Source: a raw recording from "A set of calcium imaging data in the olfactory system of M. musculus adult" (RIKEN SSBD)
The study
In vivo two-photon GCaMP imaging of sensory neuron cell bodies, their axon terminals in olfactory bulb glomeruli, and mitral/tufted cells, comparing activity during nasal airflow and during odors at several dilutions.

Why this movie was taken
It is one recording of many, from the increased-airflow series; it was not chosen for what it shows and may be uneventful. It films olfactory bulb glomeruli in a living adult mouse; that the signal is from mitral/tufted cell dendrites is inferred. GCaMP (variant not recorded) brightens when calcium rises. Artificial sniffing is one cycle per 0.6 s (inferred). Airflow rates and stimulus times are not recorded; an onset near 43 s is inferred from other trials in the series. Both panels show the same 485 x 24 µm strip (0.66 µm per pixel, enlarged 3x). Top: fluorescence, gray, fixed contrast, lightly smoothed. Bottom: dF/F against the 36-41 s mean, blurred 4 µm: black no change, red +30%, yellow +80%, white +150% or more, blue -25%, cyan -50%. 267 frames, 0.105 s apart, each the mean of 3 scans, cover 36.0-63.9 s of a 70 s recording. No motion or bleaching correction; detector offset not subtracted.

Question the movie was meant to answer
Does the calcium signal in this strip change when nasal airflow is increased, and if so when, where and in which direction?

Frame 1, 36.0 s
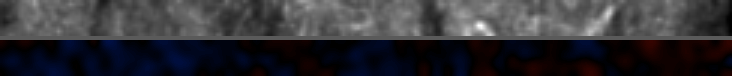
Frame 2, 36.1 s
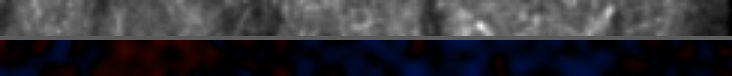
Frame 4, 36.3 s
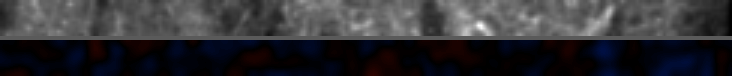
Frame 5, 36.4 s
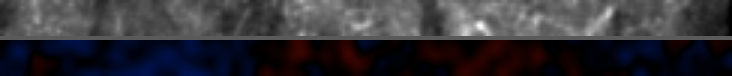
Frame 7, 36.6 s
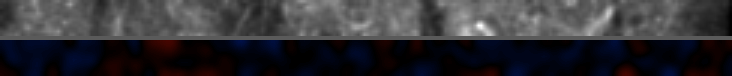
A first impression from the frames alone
Two neighbouring regions keep opposite sniff timing before, during and after the airflow response, and the onset lag resembles the resting lag. Seen: at rest the first region swings about 3-4% and the second 2-3%, roughly half a 0.6 s cycle apart. At onset the second region starts about 0.2 s later, in the plateau it peaks about 0.3 s later, and the opposite timing is still present at 59.9-63.9 s. The first region's rise at 43.2-43.45 s falls close to the time when its resting rhythm would peak. Inference: each region may have its own fixed sniff latency that stronger flow amplifies without resetting. The onset lag would then be that ordinary latency and not slow recruitment through a lateral circuit. Timing could therefore mark glomerular identity even without added odor. One cycle holds fewer than six frames, so a 0.2 s lag cannot be separated firmly from a 0.3 s lag.

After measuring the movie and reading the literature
Neighbouring smell-map regions keep opposite sniff timing
In one recording, two neighbouring patches of a mouse's olfactory bulb brightened at nearly opposite moments in 44 of 46 inferred sniff cycles, before, during and after a presumed rise in airflow; this is real here but resembles sniff timing already known without odor, and its cause was not tested.

What could not be tested comes first. There was no second movie, airflow trace, second label, second sniff period or block of inhibition. Mechanism is therefore open, and all counts come from one recording and one airflow onset.

What is seen: two regions of the olfactory bulb's glomerular layer brighten at opposite moments of a 0.601 s cycle, taken to be the artificial sniff. They lie within 60 degrees of antiphase in 44 of 46 cycles: 11 of 11 at rest, 18 of 19 in the response, 11 of 11 in recovery. A far-left region gives 17 of 46 and the pair with its rhythm removed 13 of 46. The two exceptions are the onset cycle and the last cycle. Mean lag is 0.298 s at rest, 0.276 s in the plateau and 0.321 s in recovery, and both panels agree. Phase is uniform inside each region; two of three dark gaps share part of the first region's timing.

Could the processing make it? Averaging three scans and blurring treat both regions alike, and a whole scan offset is only 21 degrees. In-plane x motion is too small to produce it, with an injected shift as control; some y motion is present, and regressing motion out lowers plateau amplitude by about 12-14% but leaves the lag. Depth motion is unmeasured.

Against the first reader's reading: the onset lag is 0.18 s at half-rise and 0.23 s at peak, shorter than the resting 0.298 s, and the onset cycle is not in antiphase. For it: the second region's first peak falls on its resting schedule, 43.70 s against 43.68 s; the first region's is about 0.09 s late. The lag also differs by 28 degrees between plateau and recovery (p 0.003), but a test that keeps slow drift gives 16%, so I withdraw it as a finding.

The favoured account is that each region has its own sniff phase, which stronger flow amplifies. Lateral inversion is weakened, not excluded: the second region's trough did not deepen when the first jumped, and 15 plateau cycles show no peak-trough link. Mixed mitral and tufted signals remain possible.

The nearest paper opened, PMC7378796, already shows different sniff phases without odor in mitral and tufted calcium signals. The probable source paper, inferred to be Iwata et al. 2017, concerns airflow phase by its title but was not readable. What is left is one pair's lag followed through one flow step: a clear example of a known kind.

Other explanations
1. R2 is R1 inverted by lateral inhibition, 15%. For: near 180 deg. Against: while R1 rose to +25% and +61% (43.24-43.34 s), R2's trough was -0.018, no deeper than most resting troughs; R1 peak against R2 trough r -0.11 (15 cycles). Not decisive: excitation of R2 may hide inhibition, n is small, and the plateau cycle-amplitude correlation of 0.71 fits either common drive or inhibition.
2. Different mitral and tufted mixes in the two regions, 20-25%, compatible with the main account (PMC7378796). Not testable here.
3. Slow lateral recruitment sets R2's onset, 10-15%. Against: R2's first peak is on its resting schedule. For: onset lag differs from resting lag, and the onset cycle breaks antiphase.
4. Movement or focus, under 5%. In-plane x motion was tested with a positive control: 0.1 px injected, 0.097 recovered; a 0.3 px x shift of the static image changes brightness only 0.0004-0.0015. Regressing x and y motion out leaves 185, 163, 195 deg but lowers plateau amplitudes from 0.108 to 0.093 (R1) and 0.059 to 0.052 (R2). Some motion fits exceeded their error (whole-strip y 0.025, SE 0.008, in plateau); the R1 fit reached 0.059 px (SE 0.026). No y injection was run. Depth movement and vascular pulsation were not measured; uniform sign in structured regions argues against them.
5. Aliased heartbeat, unlikely: matches the inferred 0.6 s cycle; no pulse record (inference).

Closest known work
Nearest opened: PMC7378796 (opened). Same: sniff-locked calcium without odor in OSN terminals, tufted and mitral cells, with different preferred phases by cell type (tufted calcium mean 280 ms after inhalation, mitral broad). Differs: natural sniffing, no airflow step, M/T measured as cells. Left as new: only the following of one pair's lag through one flow step, in one movie.
- PMC3027679 (opened at search words): rat M/T spikes and LFP with controlled flow including deodorized air; some M/T cells gained respiratory patterning when air was applied; slow LFP did not change with flow rate. Differs: electrophysiology, no pairwise lag.
- PMC6597857 (opened at search words): artificial inhalation, GCaMP; clean-air responses rare (22 of 231 superficial tufted, 0 of 89 mitral cells), some clean-air suppression. Differs: 0.25 Hz inhalations.
- PMC13116878 (opened): glomerulus-specific basal activity affected by airflow; no sniff phase.
- PMC6325545, PMC6306510, PMC12236928 (opened at search words): not the same measurement; no match in the last.
- Iwata et al. 2017 Neuron: not opened, no PMC id found.

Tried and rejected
- A post-response shift of R1 relative to R2 (claimed in my first draft): now not established. All four sub-pairs show 26-31 deg, and R1 against far-right shows 35 deg, but R1 against the middle region shows only -4 deg, so it is not R1 alone that moves; circular shifts equal it in 16% of cases.
- Movement: unlikely in-plane, depth untested.
- 2.3 Hz null: rejected as leaking, replaced.
- Amplitude correlation as a test of inhibition (r 0.49, 0.71, -0.10): not decisive.
- Simple two-valued inversion across the strip: other regions hold intermediate phases.
- Duplicate frames: none; saturation 0.03% overall, 0.14% in R2.
- Absolute phase across windows depends on assumed frequency; only relative lags are used.
- Processing: the 3-scan mean and blur act alike on both regions. Even a full 35 ms scan offset is only 21 deg, so it cannot make 165-192 deg, though it could shift smaller lags between regions. The 36-41 s baseline scales amplitude, not phase. The 27.9 s excerpt limits the test to one onset.

